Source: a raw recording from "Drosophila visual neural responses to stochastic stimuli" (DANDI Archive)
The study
The authors image neurons of the motion-detection circuit in the optic lobe of living fruit flies viewing visual stimuli. They alter ion channel expression in single cell types to ask how input timing sets the speed tuning of motion detection. Direction-selective T4 cells (light edges) receive excitation from Mi1 and Tm3 and inhibition from Mi4 and CT1.

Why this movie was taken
It is one of many recordings collected to measure cell responses with and without such manipulations. This is a female control fly, no manipulation listed (Mi1_ArcLD). Two-photon imaging (930 nm) shows Mi1 neurons with the voltage indicator ArcLight, which dims slightly on depolarisation. One greyscale panel: fluorescence, fixed contrast. The clip runs 0 to 59.69 s (195 frames, about 0.31 s apart), an excerpt from raw frames 5321-6100 of 8498. Four raw frames are averaged per frame, with 1 px smoothing, so fast or small voltage signals may not be visible. Times assume 13 Hz; a header says 3 Hz, taken to be an error. Frames appear already motion-corrected, which can leave jumps or black margins; bleaching is uncorrected. Stimulus content and timing in this clip and scale are not recorded; orientation may be rotated or mirrored. Horizontal stripes or uniform flicker are probably stray stimulus light. The clip was not chosen for its content.

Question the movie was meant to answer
How does the fluorescence of Mi1 neurons, as a report of membrane voltage, behave over time in a control fly during a visual-stimulus session?

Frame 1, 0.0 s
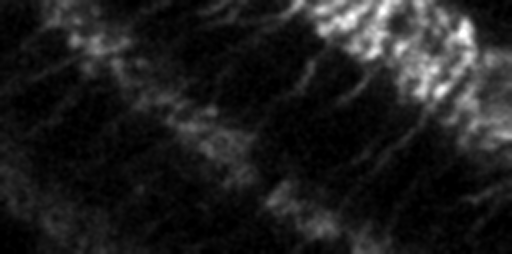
Mi1 neurons are columnar interneurons of the fly medulla, repeated once per point in visual space. From other work, each receives input from the lamina neuron L1 in the outer medulla and sends a process inward, with arbors around layers M1, M5 and M9-M10. L1 hyperpolarises to light and releases less inhibitory glutamate, so Mi1 depolarises at brightening. In M10, Mi1 releases acetylcholine onto T4 dendrites, where its timing relative to the other inputs helps set speed tuning. Mi1 signals largely through graded voltage, which ArcLight reports as slight dimming on depolarisation. This control recording probes that signal with channel expression unaltered.

Here the Mi1 population shows its layered anatomy: a dense, bright sheet of tangled arbors, a fainter parallel band and a third, very dim one, with thin neurites crossing the nearly empty neuropil between. These are probably the three arbor layers, though the unrecorded orientation leaves it open whether the bright sheet is the outer or the inner one. Its brightness probably reflects packed membrane, indicator expression and focal depth more than voltage. One frame therefore gives a baseline but cannot say whether these cells are resting, depolarised or hyperpolarised.

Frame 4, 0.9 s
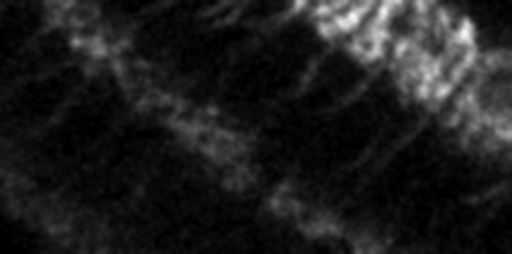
The Mi1 neurons dim slightly over this first second, and they do so in both main layers: the dense arbor layer and the middle band each lose about 4-5% between 0.6 s and 0.9 s or just before. That is the direction and scale expected of an ArcLight depolarisation, but the change is not clean. Dimming from voltage alone should lower a membrane's brightness without altering its apparent shape. Here the fine texture blurs, and the thin neurites leaving the layer fade, sharpen and fade again, with one traceable a little further into the neuropil as others grow fainter.

Neurites do not regrow on this timescale, so the focal plane is probably cutting slightly different depths of the same fibres as the living brain moves, perhaps from muscle activity or haemolymph pumping. In-plane motion correction cannot undo such shifts. The middle band keeps its patchy outline, so the layered arrangement is unchanged. A shared graded response could contribute to the dimming, and a brief one could still be hidden, since each frame averages about 0.3 s.

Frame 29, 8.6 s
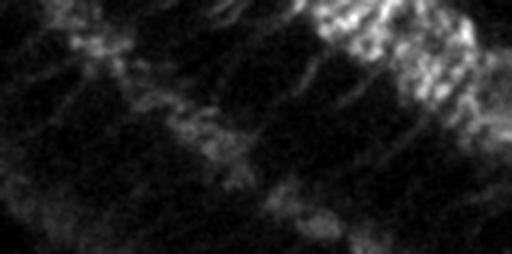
The Mi1 population dims and then recovers slowly over these eight seconds. The dense arbor layer does not regain its starting brightness after 0.9 s: it sits about 4-5% below it from roughly 2.5 to 6.5 s and is nearly back by 8 s. The middle band is lowest earlier, near 1-3 s, and ends brighter than it began. A shift of a few percent is the size ArcLight could give. In cultured cells it loses 30-40% for 100 mV (PMC4242678), so 5% would need roughly 12-17 mV across the whole layer. The layers recover at different times, however, which a graded potential shared along each short Mi1 cell would not predict.

The thin neurites show that the focal plane is moving meanwhile. The long one leaving the dense layer almost disappears around 5 s and is traceable again by 6 s, while the arbors above change by only a few percent. Near-loss of one segment alone is hard to explain by voltage.

If the stimulus was stochastic, columns viewing different points could also depolarise at different times, leaving little common signal.

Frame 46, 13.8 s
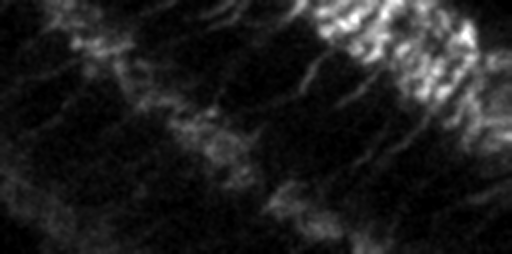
The Mi1 neurons brighten together: from about 9.5 s both the dense arbor layer and the middle band sit some 3% above their average for the clip so far, and they hold that level to 13.8 s. Brightening is the direction of hyperpolarisation, but a slightly better depth for both layers would look the same. Within this plateau the dense layer softens at 12.9 s, then by 13.8 s its knots and the neurites below it are crisper and brighter. The layer's average brightness is unchanged between those moments, so the light is only redistributed, as a change of focus or of movement blur would do and voltage would not. The same fibres stood out at 10.5 s and were fainter by 11.1 s.

The sharper view adds anatomy: one neurite leaving the dense layer bends and continues faintly toward the middle band, and two others run roughly parallel farther along the layer. This supports reading them as columnar Mi1 processes linking arbor layers, the path by which graded signals would spread between them. In the middle band, a ring-shaped profile appears at 9.5 and 11.1 s but is less distinct in between. It is probably labelled membrane around an unlabelled core, or around a swollen Mi1 process, cut at changing depth.

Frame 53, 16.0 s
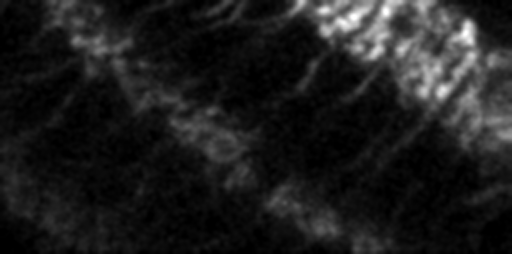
The Mi1 neurons stay at their brighter level until 15.7 s, then both layers drop by about 5% within one 0.3 s step to 16.0 s. A shared drop is what a widespread depolarisation would give. Yet the dense arbor layer turns from soft to crisp in the same step, with its main knots in the same places, so the tissue also shifted or came to rest, and one step cannot separate the two causes.

The neurites do not change together. The two parallel ones farther along the layer lose definition at 14.5 s, are distinct again at 14.8 s and can still be traced at 16.0 s, while a neighbour is clear right up to where it joins the arbors. Separate columns could differ in voltage, but ArcLight's range would hardly make a neurite fade and return within 0.3 s. Small movements of the brain, back and forth through these fibres, explain it better.

In the middle band, a ring-shaped profile is distinct at 14.8 and 16.0 s but blurred at 15.7 s. If it is the ring noted earlier, its return favours a lasting structure, such as a swollen process or membrane around an unlabelled core, over a chance pattern of noise.

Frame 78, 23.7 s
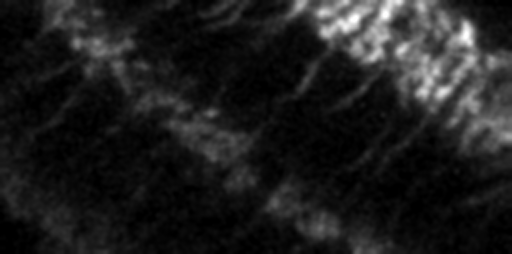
The Mi1 neurons keep a modestly lower brightness at first, about 3-5% below the level before 16 s in both layers, and recover part of it by 21-23 s. A weak, slow depolarisation would look like this, but so would a slow change of depth, and the faster changes clearly look like movement. The dense arbor layer and its neurites soften together at 17.2 s and recover by 18.5 s. The two parallel neurites farther along the layer nearly vanish at 19.1 s, stand out at 19.4 s, fade at 19.7 s and are distinct at 21.2 and 23.7 s. The dense layer's crispest moments in this stretch include 18.5, 20.9 and 23.7 s, spaced about 2.5 s apart, which suggests a rhythmic movement.

By 23.7 s the bent neurite can be followed from the dense layer almost to the middle band, and other thin processes continue on that band's far side. This strengthens the reading of Mi1 as columnar cells spanning several layers, though no single cell is traced through all three. The ring-shaped profile in the middle band is less distinct while these neurites are sharp, so it may lie at a slightly different depth. The partial recovery argues against strong bleaching.

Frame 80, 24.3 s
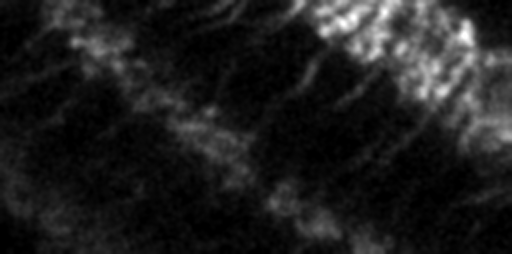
The Mi1 neurons show no separable voltage response over these 0.6 s; the dense arbor layer softens slightly at 24.0 s and its main knots are crisp again by 24.3 s. The bent neurite dims and returns with them, as expected if the plane briefly left these fibres and came back.

The return is incomplete in places. One clump of arbors at the layer's edge is fainter and less defined at 24.3 s than at 23.7 s, though knots beside it have recovered, and one of the two parallel neurites is weaker than its partner. Beyond the middle band, one thin process fades while another becomes traceable farther. A local depolarisation could dim a single column, but it would not redraw the texture or bring a different fibre into view. The tissue has more probably returned with a slight tilt or local deformation, which would make single-column brightness here an unreliable voltage readout.

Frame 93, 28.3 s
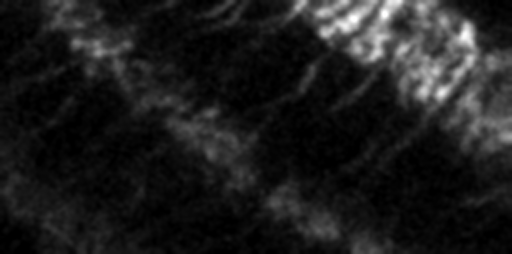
The Mi1 neurons dim a little at the end of these four seconds: by 28.3 s the middle band has lost about 6-8% of its brightness since 24.3 s and the dense arbor layer about 3%. Depolarisation would give this direction, but the two layers differ in size, and by 28.3 s both are also unusually crisp, so a shift or tilt of the tissue remains at least as likely. The two parallel neurites are well defined at 27.1 s, weak at 27.7 s and partly back at 28.3 s, while the arbors above change by only a few percent. The bent neurite is again followed almost to the middle band. Fading of separate stretches of fibre within half a second fits movement through the plane better than a graded potential shared along each cell.

The sharper plane shows the dense layer partly built of oblique strands separated by dark gaps, running roughly in line with the neurites leaving it. One strand and its neighbouring gap persist throughout, so they are real structure. The strands are probably Mi1 processes or arbors grouped by column, and the gaps unlabelled cells, though single cells cannot be separated here.

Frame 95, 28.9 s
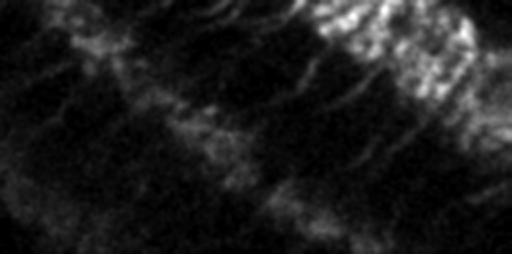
The Mi1 neurons show no voltage response separable from movement over these 0.6 s. The dense arbor layer keeps its oblique strand, the neighbouring gap and its main knots, but the finer texture between them is redrawn: some gaps look hazier at 28.6 s, and a small dark core edged by labelled membrane is clearer at 28.6 and 28.9 s than at 28.3 s. Depolarisation would dim membrane, not rearrange it, so the plane has probably moved slightly through the arbors.

The neurites change in opposite directions. By 28.9 s the bent one's continuation toward the middle band is fainter, while its neighbour can be followed farther from the arbors and the two parallel ones are better separated. Beyond the middle band, another thin process becomes traceable with a kink. This mix of gains and losses fits a small depth or tilt change better than a shared graded potential, though weak responses in single columns could still be hidden.

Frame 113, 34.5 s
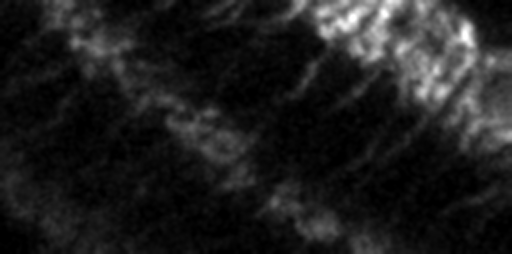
The Mi1 neurons go through a shared dip and recovery over these 5.6 s. From about 29 to 31.7 s the dense arbor layer and the middle band are mostly 3-6% dimmer than a few seconds earlier, and by 32.3-33.5 s both have regained their brightness. A depolarisation lasting two to three seconds would look like this, but the texture was redrawn as the dip began and parts of the dense layer brightened while others dimmed, so a temporary depth or tilt shift is the better explanation. The recovery argues against bleaching.

The bent neurite and its neighbour weaken at 29.8 s, return by 30.8 s, shorten again at 31.7 s and recover by 32.6-33.5 s, while the layer's main knots stay in place. Losing stretches of fibre while the parent arbors persist again points to small depth shifts.

At 33.5 s the bent neurite reaches almost to the middle band while the ring-shaped profile there is also distinct, and at 34.5 s both can still be made out. This weakens my earlier inference that the two lie at different depths; tilt could bring them into focus together or apart.

The dark gap beside the oblique strand persists and is cleaner at 34.5 s, roughly in line with a neurite leaving the layer. It is probably an unlabelled columnar process, glia or a trachea between Mi1 arbors.

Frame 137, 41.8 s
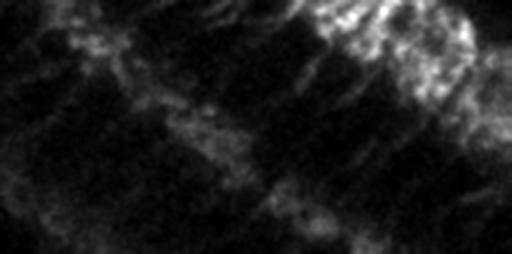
The Mi1 neurons still show no voltage response separable from movement over these 7.3 s. The dense arbor layer keeps its main knots and oblique strand at similar brightness, so neither a sustained depolarisation nor strong bleaching is evident. The two parallel neurites fade by 35.7 s and return by 36.9 s. One is then followed far toward the middle band at 39.4 s, but both are fainter by 41.8 s. The middle band's ring-shaped profile has also lost its outline by then, while the strand and its neighbouring gap remain crisp. A graded potential should not erase an outline in one layer and spare texture in another, so small depth or tilt shifts remain the better explanation.

The gap varies in width and sharpness but never fills or moves along the layer, supporting a lasting unlabelled structure. Its identity is still open: unlabelled neurite, glia or trachea. One parallel neurite meets the arbors close to the gap's inner end, so this Mi1 process probably runs alongside that structure.

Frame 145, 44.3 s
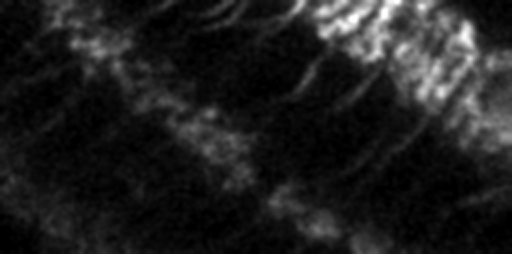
The Mi1 neurons show no voltage response separable from movement over these 2.5 s. Their dense arbor layer sharpens abruptly by 42.2 s, is softer on and off between 43.1 and 44.0 s and is crisp again by 44.3 s, yet its average brightness stays within about 2%. Hyperpolarisation would brighten ArcLight without making strands narrower and gaps cleaner, so the brain has probably shifted in depth, or simply held still, at the crisp moments. The neurites beneath do not keep step: the parallel pair fade at 43.7 s and are distinct by 44.0 s, while the dense layer is still soft, and the bent one's faint extension toward the middle band comes and goes.

In the crisp moments at 42.2 and 44.3 s, a second, narrower dark slot opens on the other side of the oblique strand, which then stands out as a slender process between two gaps. This favours labelled Mi1 processes alternating with unlabelled columnar elements, perhaps other neurons or glia, over a single isolated gap such as a trachea. The neurite near the main gap again meets the arbors close to its inner end, but its continuity with the strand is not resolved.

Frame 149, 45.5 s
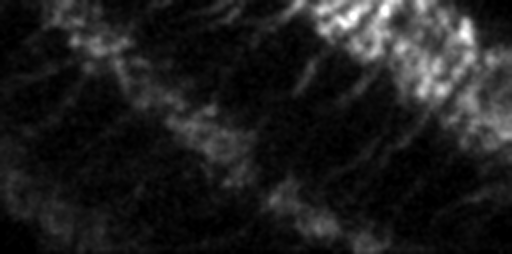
The Mi1 neurons dim briefly over these 1.2 s: between 44.9 and 45.2 s the dense arbor layer and the middle band both lose about 4-5%, with only slight recovery by 45.5 s. A shared drop of this size could be a depolarisation, but structures are again going in and out of view, so movement is at least as likely. The bent neurite's extension toward the middle band can be traced at 45.2 s but is lost by 45.5 s, while a short straight process at the edge of the middle band becomes clearer. One fibre fading as another appears fits small depth or tilt shifts. The ring-shaped profile is distinct at 44.9 s, when the dense layer is relatively soft, so the two layers need not come into best focus together.

The main gap stays open throughout. The second slot also persists, but becomes more of a pocket as the slender strand beside it breaks into beads. The beads could be varicosities or branch points on an Mi1 process, or several arbors cut in line, so the strand may not be one continuous process.

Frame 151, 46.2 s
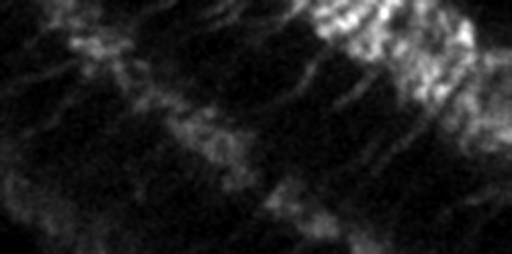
The Mi1 neurons recover their brightness over these 0.6 s: both layers regain about 4% from 45.5 to 46.2 s. As a voltage change this would be a return from a brief shared depolarisation, but mixed changes in the fibres make a depth or tilt shift equally plausible. The bent neurite regains its faint extension toward the middle band by 46.2 s and its neighbour becomes better defined, while one of the two parallel neurites fades beside its still-traceable partner. The middle band's ring-shaped profile has a rounded outline at 45.8 s and a narrower, drawn-out core at 46.2 s, as expected if the plane cuts it at a different depth. Main knots of the dense arbor layer stay in place.

The oblique strand, beaded at 45.5 s, looks more continuous by 46.2 s and lines up through a bright knot with the traceable parallel neurite, while the main gap runs straight alongside. This tips the balance back toward one Mi1 process with varicosities or branch points, passing through the arbors and out toward the inner or outer layers. Overlapping fibres from neighbouring columns could still produce the same alignment.

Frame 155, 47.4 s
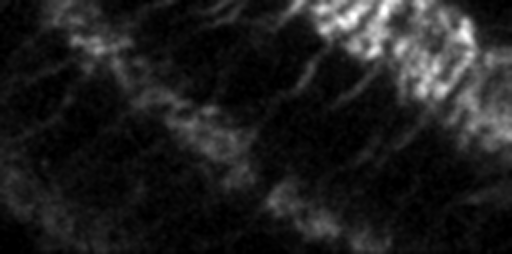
The Mi1 neurons show no voltage response separable from movement over this 1.2 s. The dense arbor layer is sharpest at 46.8 s and still crisp at 47.4 s with its main knots in place, yet its average brightness hardly changes, so light is being redistributed among the same membranes rather than raised or lowered by voltage. One parallel neurite weakens while its partner, faint at 46.2 s, is traceable again. The middle band's ring-shaped profile, clear at 46.8 s, loses much of its outline by 47.4 s, so depth or tilt shifts remain the better reading.

By 47.4 s the bent neurite can be followed faintly to the edge of the middle band, the best evidence so far that one Mi1 process spans these two layers and could carry graded voltage between them.

The oblique strand is now nearly unbroken, with open gaps on both sides, and another short slit appears between arbors beyond the main gap. This favours labelled Mi1 processes alternating with unlabelled columnar elements. The link between strand and parallel neurite is still only a faint patch below the bright knot, so their continuity is unproven.

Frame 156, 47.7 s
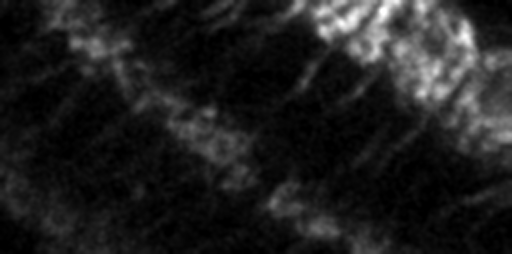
The Mi1 neurons show no voltage response separable from movement over these 0.3 s. The neurite beside the bent one, evenly labelled at 47.4 s, is now faint where it nears the arbors but keeps a brighter short stretch farther out. Voltage should be nearly uniform along so short a fibre, so the plane probably now cuts it obliquely. The bent neurite's extension toward the middle band is fainter but not lost, while that band's ring-shaped profile regains its outline and a thin process beyond the parallel neurites becomes easier to follow. This exchange between structures again fits a small depth or tilt shift.

The oblique strand breaks back into beads while the main gap stays straight and open. Its nearly unbroken look at 47.4 s therefore depended on focal depth, and a single varicose Mi1 process or several aligned arbors both remain possible. The gap is the more reliable feature, as expected for a lasting unlabelled element.

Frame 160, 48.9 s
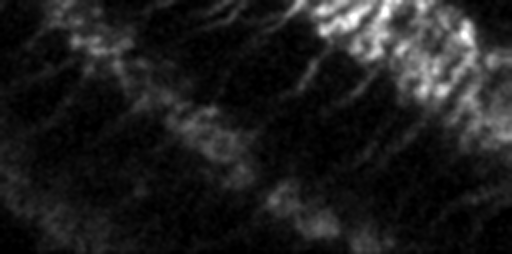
The Mi1 neurons show no voltage response separable from movement over these 1.2 s. The parallel neurite nearest the main gap is clear at 48.0 s, nearly lost at 48.3 s, back at 48.6 s and weaker again near the arbors by 48.9 s, while the two bright knots above it persist. The bent neurite reaches faintly to the middle band at 48.0 s, then shortens. By 48.9 s the dense arbor layer is crisp, yet the ring-shaped profile in the middle band has a less distinct outline, so the plane has probably shifted in depth or tilt again.

The oblique strand becomes nearly continuous at 48.9 s, between two open gaps, just as the neurite below it fades. At 48.0 s that neurite meets the arbors beneath the notch between the two knots, so it could belong to either. This weakens my earlier alignment argument that strand and neurite are one Mi1 process; they may be neighbouring fibres at slightly different depths.

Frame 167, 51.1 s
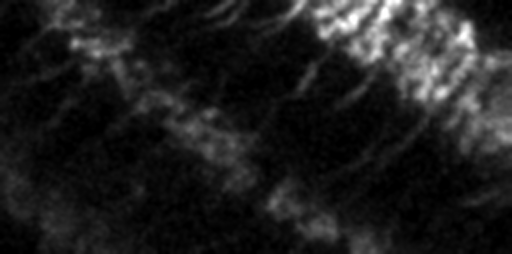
The Mi1 neurons show no voltage response separable from movement over these 2.2 s. The parallel neurite nearest the main gap is clear right up to the arbors at 49.2-49.8 s, faint at 50.5 s, almost lost near the arbors at 50.8 s and sharp again by 51.1 s, while the two bright knots above it persist. The middle band's ring-shaped profile is distinct through 49.8 s but has lost its outline by 51.1 s, just as the dense layer turns crisp and thin processes beyond the middle band stand out. Different layers sharpening at different moments again fits depth or tilt shifts.

At 49.2 and 49.8 s the oblique strand is nearly continuous while the neurite is also clear, so their opposite behaviour at 48.9 s was weak evidence for separate fibres. The neurite then meets the arbors close to the gap's inner end, under the outer edge of the nearer knot. It could therefore continue as the strand or run along the unlabelled element beside it; the join remains unresolved.

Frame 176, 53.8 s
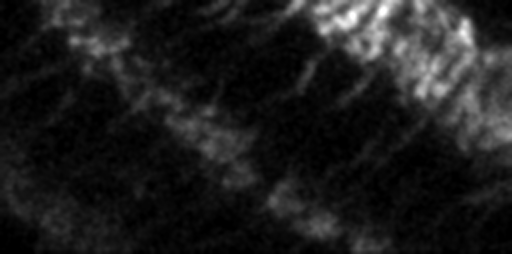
The Mi1 neurons show their most voltage-like moment at the end of these 2.7 s. They hold steady to 53.5 s; then at 53.8 s the dense arbor layer drops by about 6% in one 0.3 s step and the middle band by about 3%. The bright knot beside the main gap loses about a fifth of its brightness and its neighbour about a tenth, but the dimming spreads well beyond them. This is the direction of depolarisation across many columns at once. In cultured cells ArcLight loses 30-40% for 100 mV (PMC4242678), so 6% would mean roughly 15-20 mV averaged over the layer, a large shared response for graded neurons.

The texture is also redrawn at this step, about as strongly as at any point so far, and one knot's loss exceeds what a few percent of voltage signal would give. A depth or tilt shift therefore explains at least part of the change, and a dip in laser power or collected light is not excluded. Voltage, movement and optics cannot yet be told apart.

The oblique strand is nearly continuous at 52.3 s with the neurite below it clear, and again at 53.8 s, so whether they are one Mi1 process remains open. At 52.3 and 52.9 s the neurite again reaches the gap's inner end, beside the nearer knot. The gap itself stays open throughout, consistent with a stable unlabelled element between Mi1 arbors.

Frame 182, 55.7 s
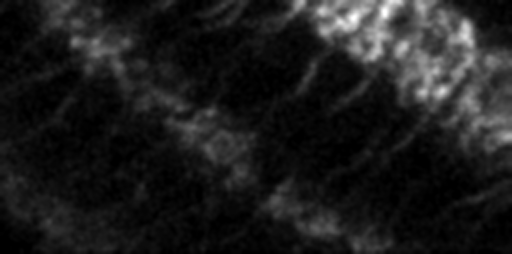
The Mi1 neurons stay dim over these 1.9 s, so the drop at 53.8 s was not a passing flicker. The dense arbor layer remains about 5-6% below its level before the drop, and the middle band continues down until it matches. The knot beside the main gap flickers from frame to frame but averages about a tenth below its earlier brightness, and the next knot is similarly reduced.

A lasting loss shared by two layers of the same cells is what a sustained depolarisation of the Mi1 population should look like. The layers keep roughly average sharpness through it, so blur alone does not explain it. A depolarisation of 15-20 mV held across nearly every column would be surprising for small graded cells, though, and the drop began with a shift in the tissue. A new depth that catches less membrane, or a fall in laser power or collected light, could give the same loss, and nothing here reports which occurred.

By 55.7 s the middle band's ring-shaped profile and the outer stretches of the parallel neurites can be made out. At 54.2 and 54.8 s the parallel neurite nearest the gap meets the arbors in line with the gap rather than the oblique strand. This slightly favours a Mi1 process running alongside the unlabelled element, though the join remains unresolved.

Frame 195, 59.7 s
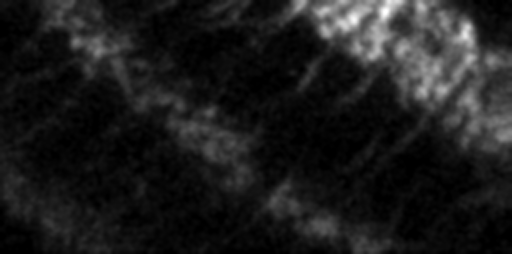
The Mi1 neurons end the clip dimmer than they began. The dense arbor layer and the middle band both average about 7% below their level before 53.8 s, the very dim third layer about 4%, and neither main layer recovers by 59.7 s. The loss spreads over most arbors and reaches the neurites. Frames from before the drop with the most similar texture are still about 6% brighter, so focus alone may not account for it, though the matches are imperfect. The candidates are a sustained population depolarisation, a new depth, and a change in laser power or light collection; without stimulus times or a second, voltage-insensitive label they cannot be separated. Bleaching is unlikely to begin as an abrupt step.

Faster flickers still look like movement. The knot beside the main gap dims at 56.9 s, partly recovers by 59.1 s and is dimmer again at 59.7 s, in step with softer texture across the layer. At 57.8 s the oblique strand is continuous between two open gaps, the bent neurite extends toward the middle band and the ring-shaped profile is distinct. By 59.7 s the parallel neurite nearest the gap is clear up to the arbors, roughly in line with the gap, while the ring has lost its outline. This again slightly favours a Mi1 process beside an unlabelled element.

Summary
Mi1 neurons are columnar medulla cells. From other work, they depolarise at brightening, when L1 releases less inhibitory glutamate, with GABAergic inhibition also contributing (PMC6845231), and pass that graded signal as acetylcholine to T4 dendrites in M10. Here the Mi1 population forms a dense arbor layer, a fainter middle band and a very dim third layer, with thin neurites between them; which layer is outermost is unknown. This architecture persisted from 0 to 59.7 s.

Two kinds of change ran through the minute. Slowly, the two main layers brightened and dimmed largely together by a few percent: dim near 1-6 s, bright from 9.5 to 15.7 s, down about 5% at 16.0 s, dim again near 29-31.7 s, and down by about 6% at 53.8 s without recovery. Quickly, sharpness came and went. The parallel neurites nearly vanished at 19.1 s, stood out at 19.4 s and were faint again at 41.8 s, while the arbors above stayed bright. The bent neurite nearly reached the middle band at 23.7 s and its edge at 47.4 s. These fast, mixed changes fit small depth or tilt shifts of a living brain, perhaps with motion blur, better than graded voltage shared along each cell.

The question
This movie answers the question only partly. Mi1 fluorescence was not constant: the layer averages wandered by about 3%, and the largest event was the abrupt drop at 53.8 s, after which the dense layer and the middle band stayed 6-7% dimmer to the end. This has the direction of depolarisation. It began with the largest texture change of the clip, would need roughly 15-20 mV across nearly all columns if it were all voltage (from ArcLight's 30-40% per 100 mV in cultured cells, PMC4242678), and could also be a depth shift or a change in laser power or light collection. It is a candidate response, not a demonstrated one. Strong bleaching is unlikely, since brightness recovered repeatedly before that step.

The movie does not show how Mi1 voltage follows the stimulus. The sharpest moments, such as 13.8, 42.2 and 46.8 s, left the dense layer's average brightness nearly unchanged, so they are not voltage signals. Averaging over about 0.3 s, unknown stimulus timing and possible asynchrony between columns could all hide real responses. The lack of a demonstrated response does not mean the cells were silent.

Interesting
1. Dark gaps flank an oblique strand in the dense layer, and the main gap stays open at 41.8, 47.7 and 59.7 s. Labelled Mi1 processes may alternate with unlabelled columnar neurons, glia or tracheae. I am confident that the gap lasts, but not what it is. A z-stack with glial, tracheal and L1 markers would test this.

2. A ring-shaped profile recurs in the middle band, distinct at 47.7 s but without an outline at 59.7 s. It could be Mi1 membrane around an unlabelled core, or a swollen process. I am moderately sure it is a real structure, because it returns in the same place. Sparse labelling with high-resolution stacks or electron microscopy could identify it.

3. The tissue's texture and small sideways shifts repeat about every 2.3-2.4 s, while layer brightness shows no such rhythm. A rhythmic pull, perhaps muscle or haemolymph pumping, is a guess, and a faster beat undersampled at 3.25 frames per second could look the same; the interval also depends on the assumed 13 Hz. I am fairly sure of movement and moderately sure of the rhythm. Faster or volumetric imaging with a voltage-insensitive second fluorophore, alongside recordings of muscle or heart activity, would separate movement from voltage, test its source and decide what the drop at 53.8 s was.

